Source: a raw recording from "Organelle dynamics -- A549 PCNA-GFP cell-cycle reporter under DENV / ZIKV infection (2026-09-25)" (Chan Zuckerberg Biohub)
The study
Live A549 human lung adenocarcinoma cells, endogenously tagged with PCNA-GFP, were seeded at 70,000 per well and left uninfected or infected with Dengue or Zika virus at MOI 5. They were imaged in 3D on the mantis label-free and light-sheet microscope. Each condition has 33 fields.

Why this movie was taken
It is one field of the uninfected control well, C2, the comparison for the infected wells. Left panel: PCNA-GFP fluorescence (white), a reporter of DNA replication foci and S phase. Right panel: label-free phase of the same field, one plane. No channel reports infection, and the machine-predicted nucleus and membrane channels are not shown. 91 frames, 30 min apart, from 3 to 48 h after the other wells were infected; 0.227 µm per pixel. Fluorescence is a projection that may not span the cells' whole depth, reduced in size, at fixed contrast with gamma 0.55; the brightest parts can saturate. Bleaching, drift and focus are uncorrected. Fields of a well may overlap, so they are not independent replicates. The field was not chosen for what it shows and may be uneventful.

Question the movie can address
In uninfected cells, how do the level and pattern of PCNA-GFP in nuclei, and the cells seen in phase, behave over 45 h?

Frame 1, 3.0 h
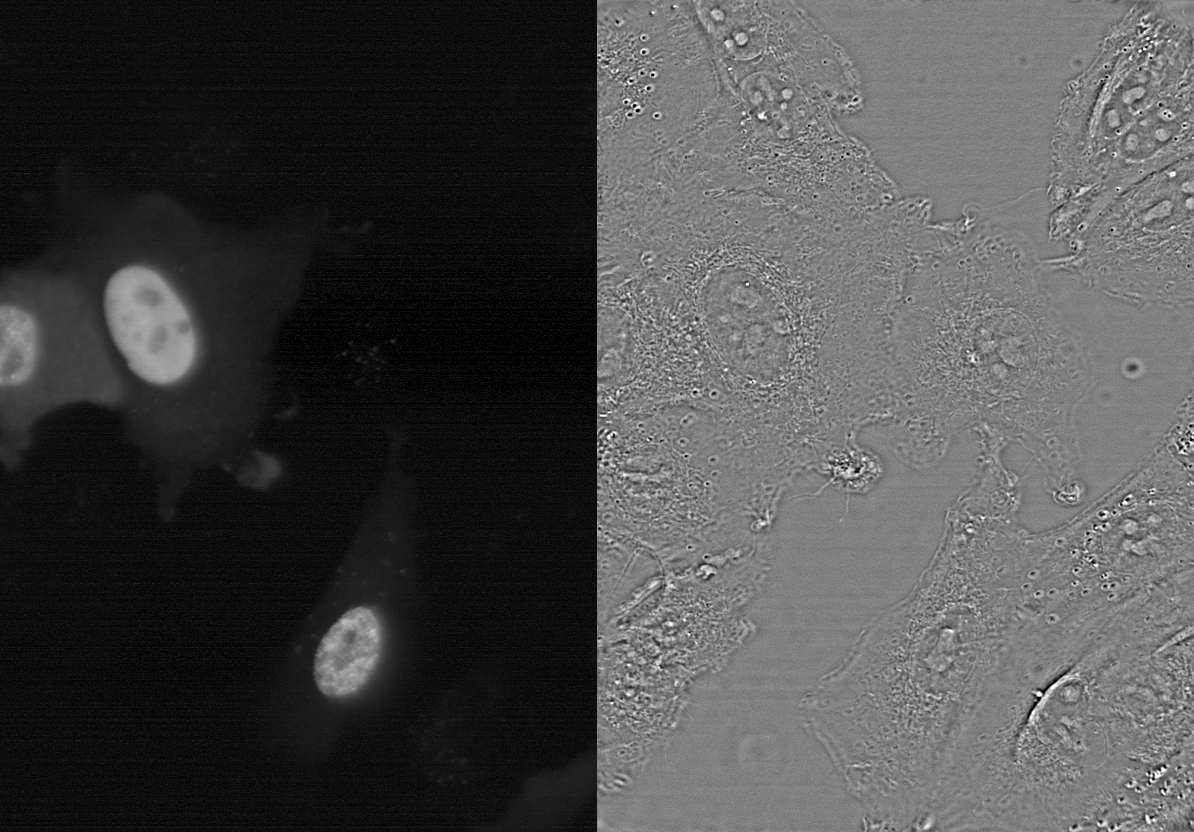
These A549 lung adenocarcinoma cells are uninfected and attached, and they set the baseline for cell-cycle behaviour in the dengue and Zika wells. PCNA is the ring-shaped clamp that holds DNA polymerases on their template. In other PCNA-tagged cells it is diffuse in the nucleoplasm in G1 and G2, gathers into replication foci in S phase, and spreads through the cell once the nuclear envelope breaks down in mitosis. The movie can therefore show replication and division without virus.

The visibly tagged cells are out of step. The lower cell is replicating DNA: its PCNA is broken into dense, fine clumps throughout the nucleus, suggesting early to mid S phase. The nucleus cut by the field's edge is similarly textured. Between the two phases without foci, the large central nucleus, smooth apart from dark nucleoli that exclude PCNA, is probably in G2 given its size, though G1 cannot be excluded from one frame.

Many neighbours have clear nuclei and nucleoli in phase but almost no GFP. They may be untagged, or quiescent with little PCNA; the speckles in one of them are probably autofluorescent vesicles. Cells are flat and spread, with ruffled margins and thin fibres bordering open space, and none is rounded for mitosis.

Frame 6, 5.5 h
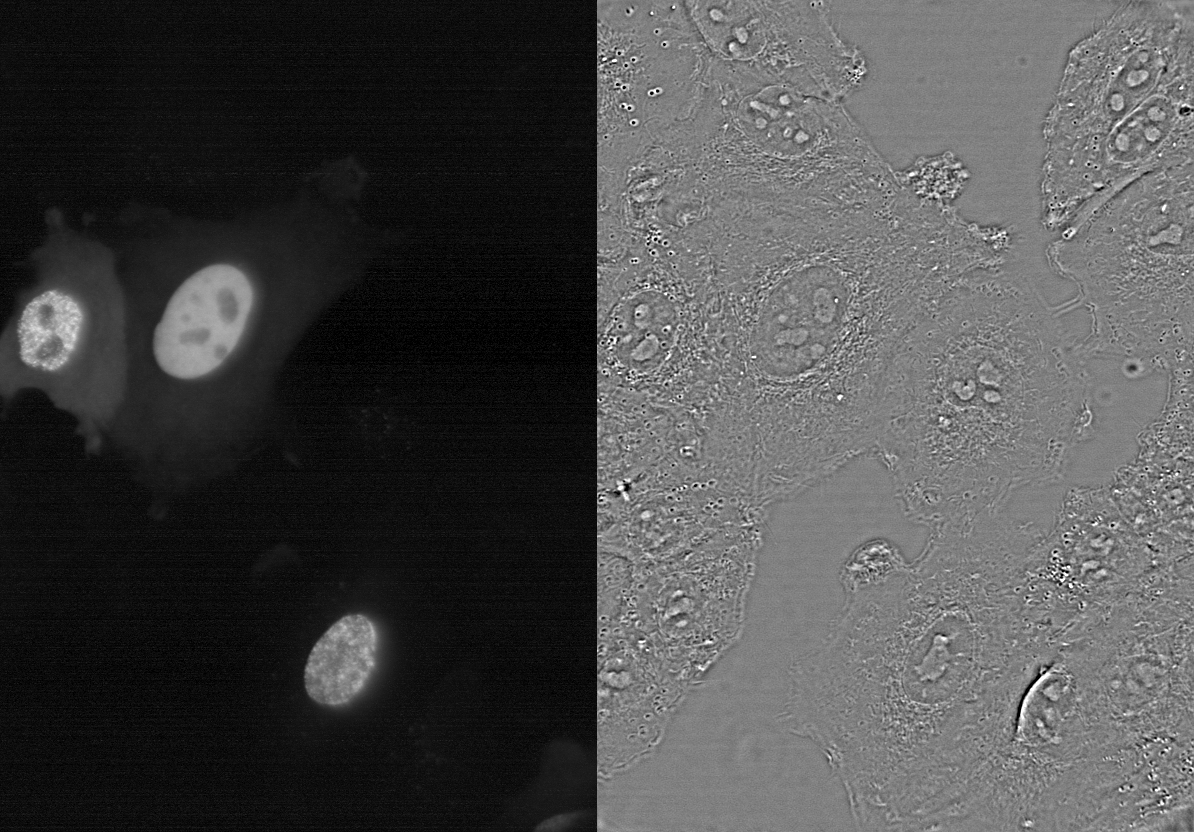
The three tagged cells stay in separate cell-cycle phases, while untagged neighbours are dividing. As the cell at the field's edge moves into view, its PCNA resolves from a dim texture into bright, discrete foci that spare the nucleoli. Clamps are concentrated at active replication sites, so it is firmly in S phase; some of the gain may be improved focus. In the lower nucleus the clumps give way to finer puncta without any loss of overall contrast, probably as early-replicating regions finish and new ones fire rather than through defocus. The nucleus grows by roughly a tenth as it replicates. The large central nucleus stays smooth while turning through roughly 60°, nearly all of it by 5.0 h, its nucleoli turning with it, probably driven by the cytoskeleton. It shows no S-phase foci, but G1 and G2 remain unresolved.

A GFP-dark cell at the opposite margin thickens and contracts by 4.0 h, becomes two rounded bodies at 4.5 h, and re-spreads by 5.5 h, consistent with division. That weakens the earlier suggestion of quiescence: this cell is probably untagged. A cell near the tagged group also rounds at 3.5 h and flattens over the next hour, possibly another mitosis.

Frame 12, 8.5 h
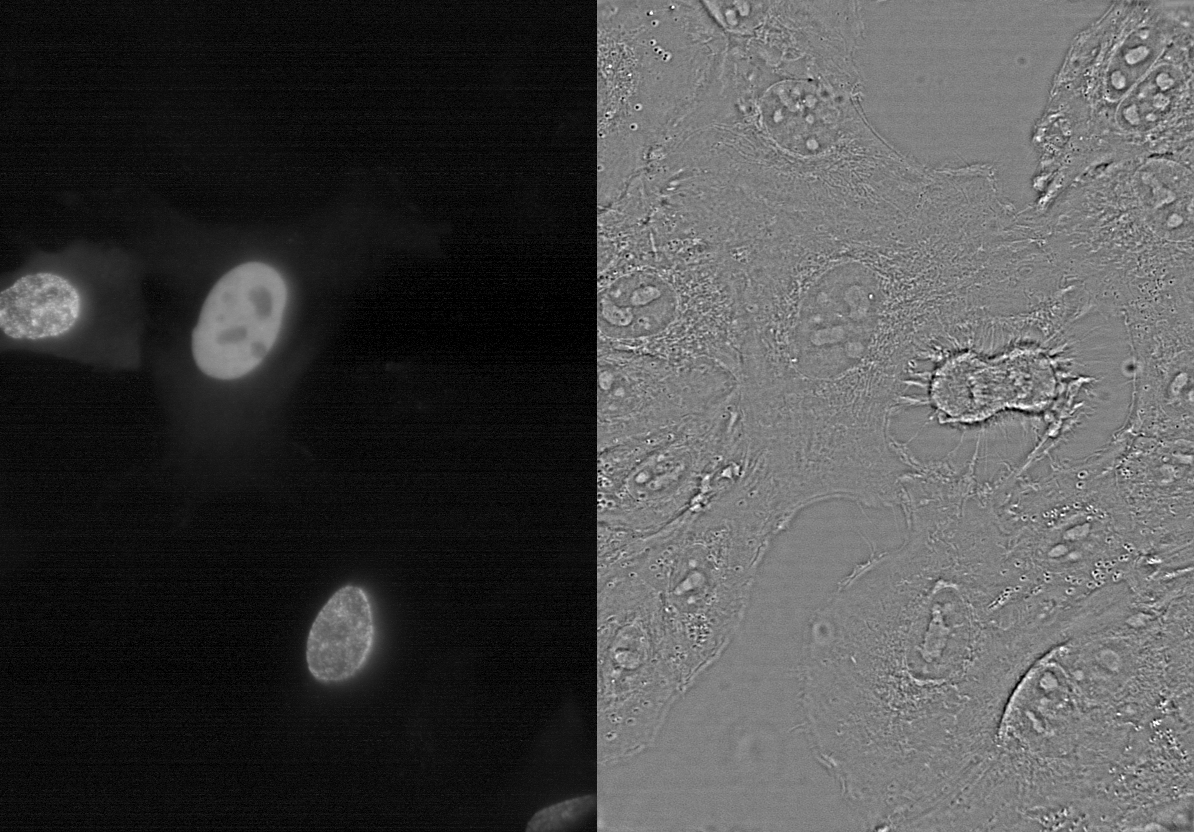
A GFP-dark cell beside the large tagged nucleus goes through mitosis, showing that untagged cells are cycling too. Its nucleoli are distinct at 7.5 h but have dissolved into a granular centre by 8.0 h, while the cell is still flat, which suggests prophase or nuclear envelope breakdown. By 8.5 h the cell has rounded and cleaved into a dumbbell, so chromosome segregation probably fell within that half hour. Radiating retraction fibres keep it anchored to its former footprint and probably guide re-spreading.

Two tagged cells are still replicating. In the lower nucleus PCNA gathers into coarser patches, then outlines the nuclear rim by 8.0 h, a pattern known from mid S phase, when peripheral heterochromatin replicates. Its lower contrast at 8.5 h may be defocus. The edge cell's foci also coarsen as its nucleus elongates, probably a similar progression. The large nucleus remains smooth, without foci, while its cell ruffles into the neighbouring gap; G1 versus G2 is still unresolved.

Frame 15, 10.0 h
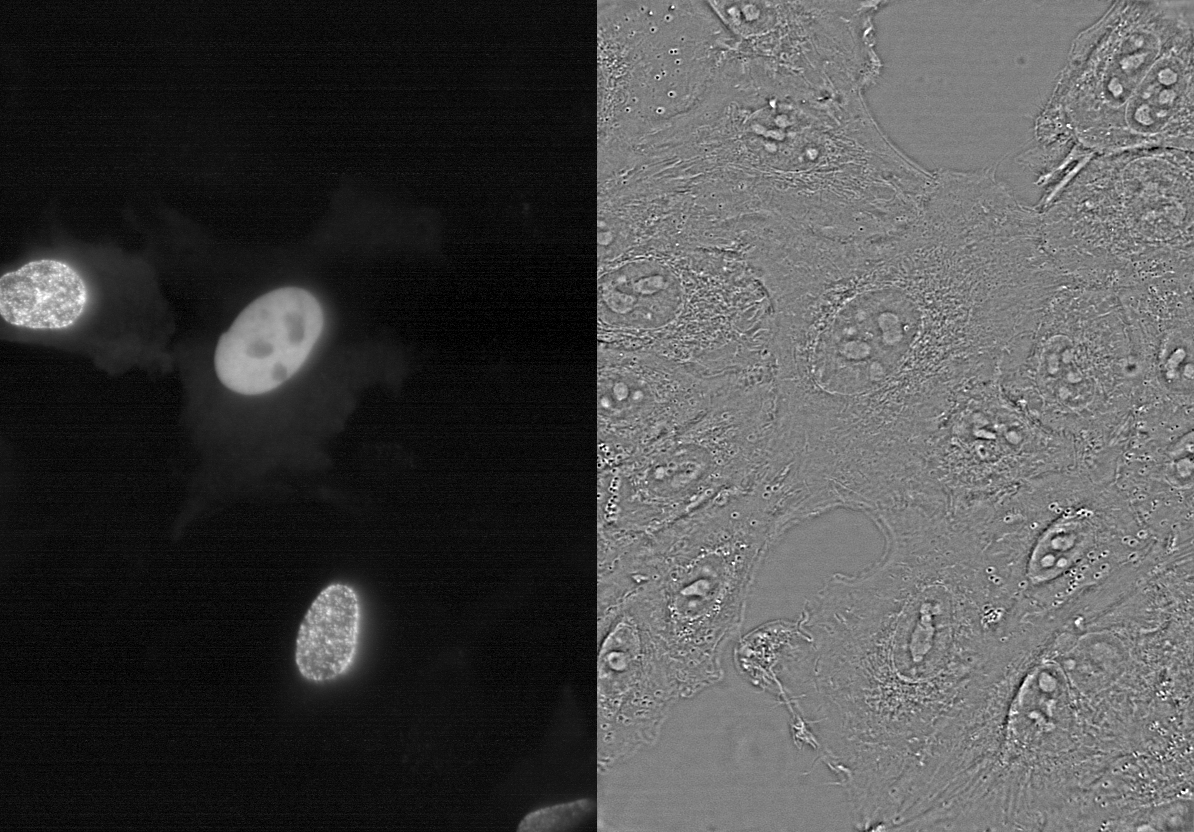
The untagged dividing cell leaves mitosis quickly. By 9.0 h its daughters have separated and are flattening within the old footprint. By 9.5 h both show nucleoli again, and by 10.0 h they are spread as ordinary interphase cells. Nucleoli return as rRNA transcription resumes, so envelope reassembly was probably rapid.

Both replicating nuclei remain in S phase. The lower nucleus has a sharp PCNA rim and internal foci at 9.0 h, so its low contrast at 8.5 h was probably defocus. By 10.0 h its interior puncta are more prominent relative to the rim, but focus may contribute and no substage change is certain. The edge cell keeps dense, bright foci.

The large nucleus has stayed smooth for 7 h without foci or mitosis. This weakens the G2 reading; G1 or an arrested G2 is also plausible. It keeps turning as it shifts within its cell.

Beside the lower cell, a nucleus-free ruffled mass with a trailing strand now meets the cells across the gap, probably a folding lamella.

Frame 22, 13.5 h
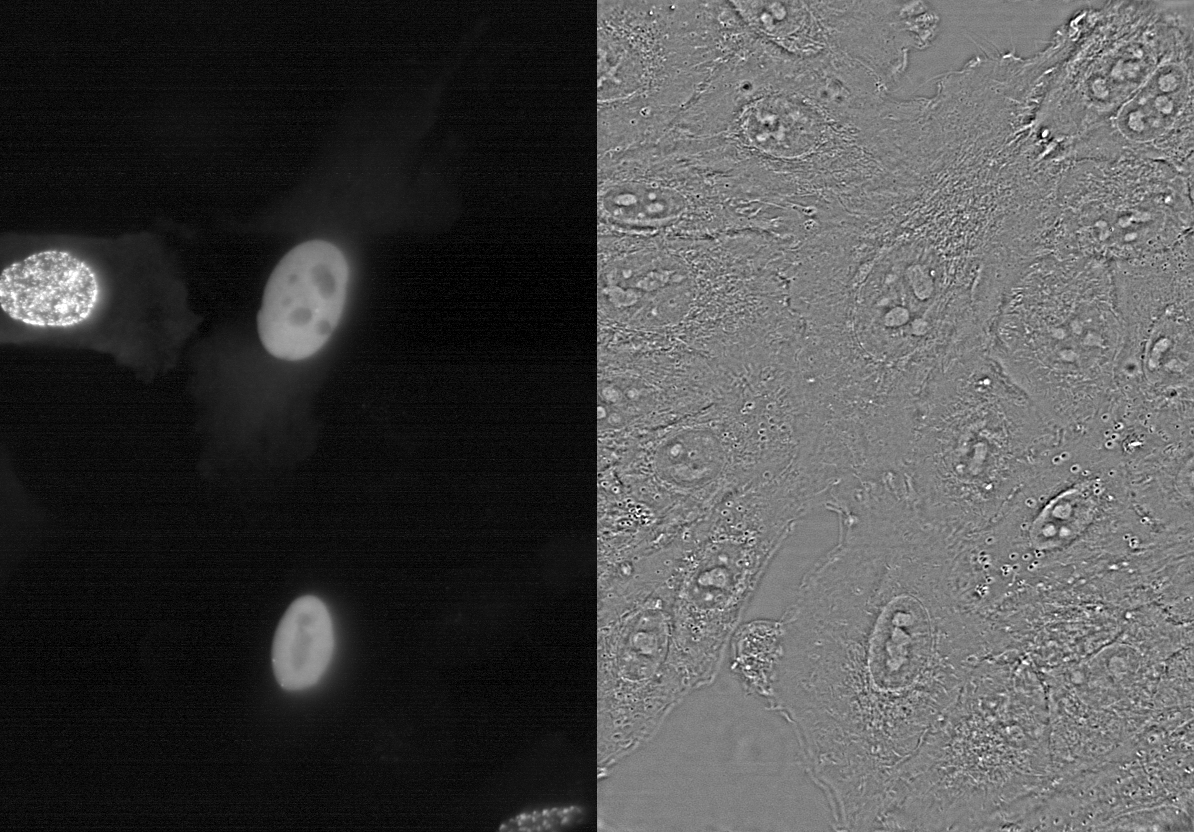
The lower tagged cell finishes replicating its DNA and enters G2. Its PCNA condenses from fine puncta into fewer, larger foci by 12.0 h, with a few very bright clumps at 12.5 h, the pattern known from late S phase, when the last heterochromatin replicates. By 13.0 h only a few specks remain in a smooth nucleus, and by 13.5 h they are almost gone. The nucleolar void stays distinct, so defocus is unlikely; the clamps have probably been unloaded into the nucleoplasm. S phase thus lasted at least 9.5 h here, but its final shutdown took about half an hour.

The edge cell's foci coarsen, suggesting it follows hours behind, and a nucleus at the lower margin now shows foci too. The large nucleus remains smooth. It is much larger than this fresh G2 nucleus, so its size is a poor phase marker and might reflect higher ploidy.

Two more GFP-dark cells round up, at 10.5 and 12.5 h, and re-flatten, consistent with continued divisions, while spreading cells narrow the gaps.

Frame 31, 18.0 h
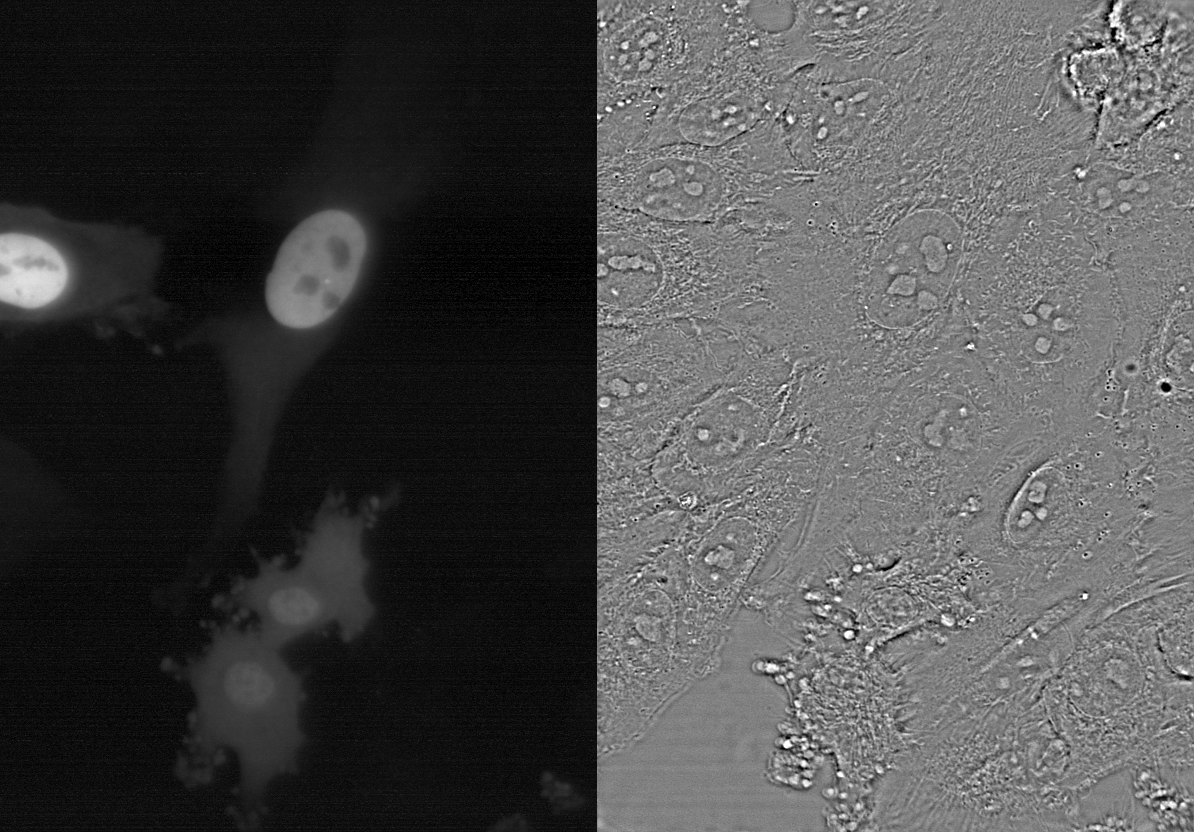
The lower tagged cell completes G2 and divides. Its PCNA stays smooth and nuclear until 16.5 h. By 17.0 h, PCNA is leaking into the cytoplasm and the nucleoli have faded, so the nuclear envelope is probably breaking down. At 17.5 h the cell is round and evenly filled with PCNA except for a dark band across its middle, probably the metaphase plate. By 18.0 h, two ragged, blebbing daughters are re-spreading. Their PCNA is still largely cytoplasmic, with faint nuclei suggesting that import has begun. G2 took about 3.5 h, and the passage from metaphase to two separate daughters half an hour or less. The dimming is probably mostly dilution through the cell rather than loss of protein.

The nucleus at the lower margin loses its foci by about 14.0 h. By 17.0 h its cell is round and its PCNA dispersed, indicating mitosis after a similarly short G2.

The edge cell's foci merge into a few large, bright clumps at 16.0 h, dwindle to specks at 16.5 h and are gone by 17.0 h. This repeats the abrupt end of S phase and supports the predicted lag of a few hours.

The large nucleus remains smooth after 15 h, making ordinary G2 unlikely, and its PCNA signal has fallen by over a third since 10 h at nearly constant nuclear size; its cell draws into a narrow tail. One GFP-dark cell rounds up at 15.0 h and is two re-spreading bodies at 15.5 h; a thick, contracted mass elsewhere could be dividing or detaching cells.

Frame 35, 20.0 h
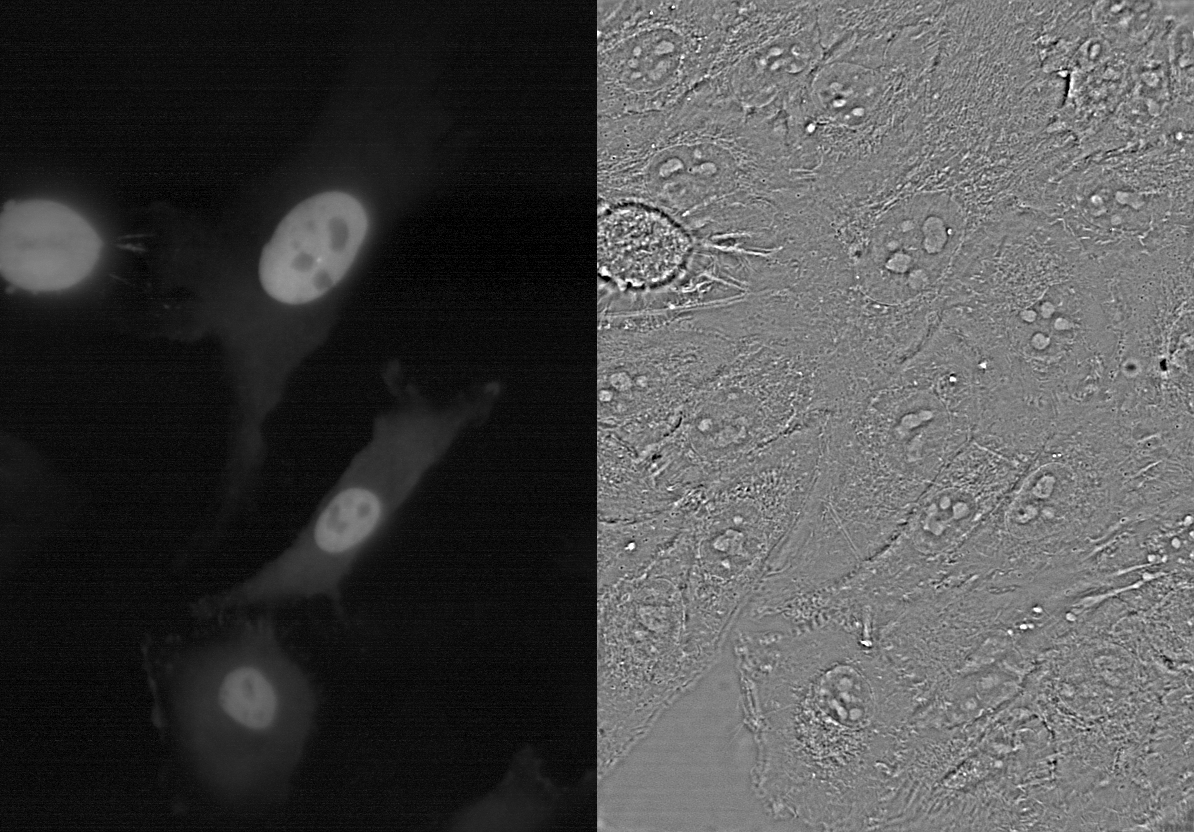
The edge cell ends G2 and enters mitosis, about 3 h after its replication foci vanished and close to the lower cell's 3.5 h G2. At 19.5 h its PCNA is still nuclear around clear nucleoli. By 20.0 h the cell is round, PCNA fills it evenly and retraction fibres tether it, so the nuclear envelope broke down within that half hour. A faint darker band across it may be a chromosome plate excluding PCNA.

The lower cell's daughters enter G1. Their nuclei brighten against the cytoplasm, and by 19.0 h nucleoli stand out as dark voids, showing resumed PCNA import and nucleolar reassembly. Neither has foci. Blebbing subsides as one flattens in place while its sister elongates and crawls away, probably completing their separation.

The large nucleus remains without an S-phase pattern after 17 h; one persistent speck beside its nucleoli is not replication-like. The thick mass noted earlier flattens into cells with visible nucleoli, favouring division over detachment.

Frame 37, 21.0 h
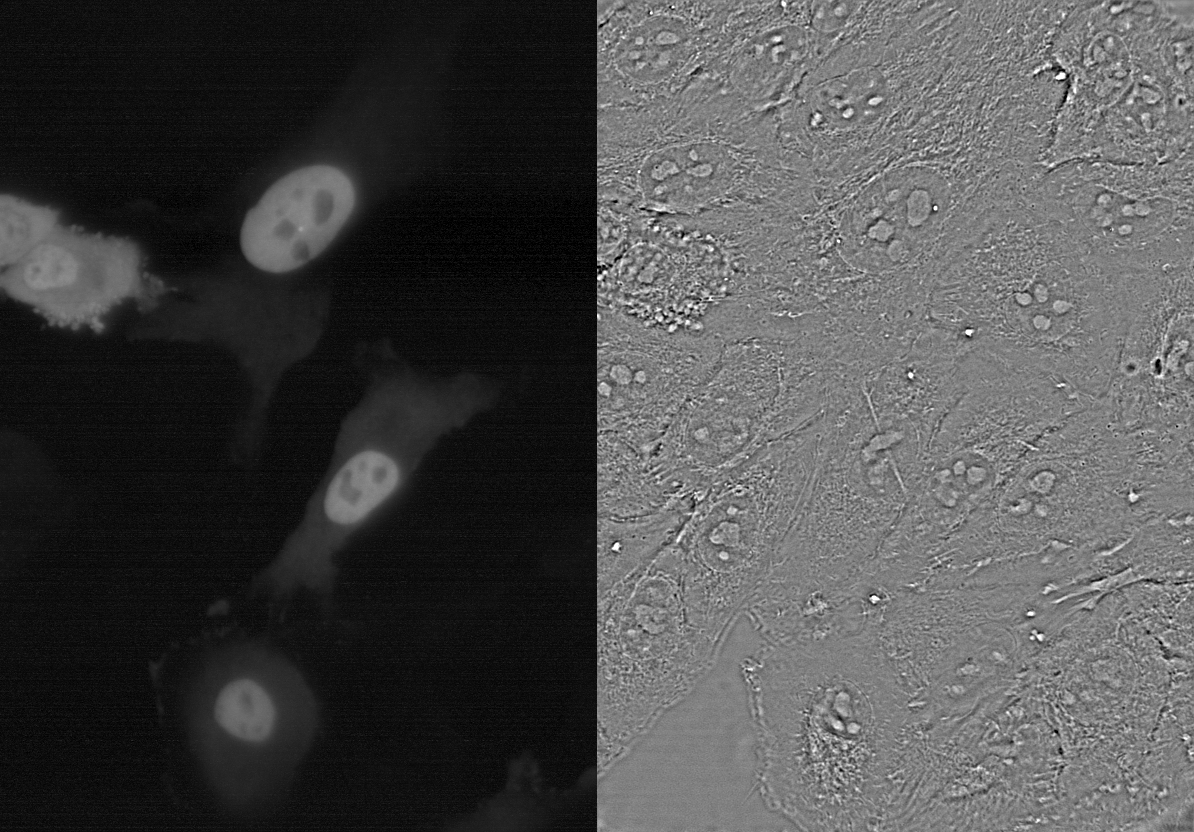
The edge cell completes mitosis and begins rebuilding its nuclei within an hour. At 20.0 h it was still one rounded cell; by 20.5 h it is two blebbing daughters with PCNA spread through each and no clear nuclei. The daughters lie on either side of the earlier dark band, which supports reading it as the chromosome plate. By 21.0 h their nuclei outshine the cytoplasm and at least one shows dark nucleolar voids, so the envelopes have probably sealed and resumed importing PCNA. Substantial PCNA remains cytoplasmic, and neither nucleus has replication foci. The daughters flatten with blebbing edges, probably as cortical tension relaxes and adhesion returns.

The lower cell's daughters remain focus-free in G1, about 3 h after division. The crawling sister's nucleus brightens and enlarges slightly as it moves farther away and shortens its trailing process, consistent with continued import and rear retraction.

The large cell likewise pulls in its narrow tail as its nucleus shifts away from it; after 18 h it still shows neither S phase nor mitosis.

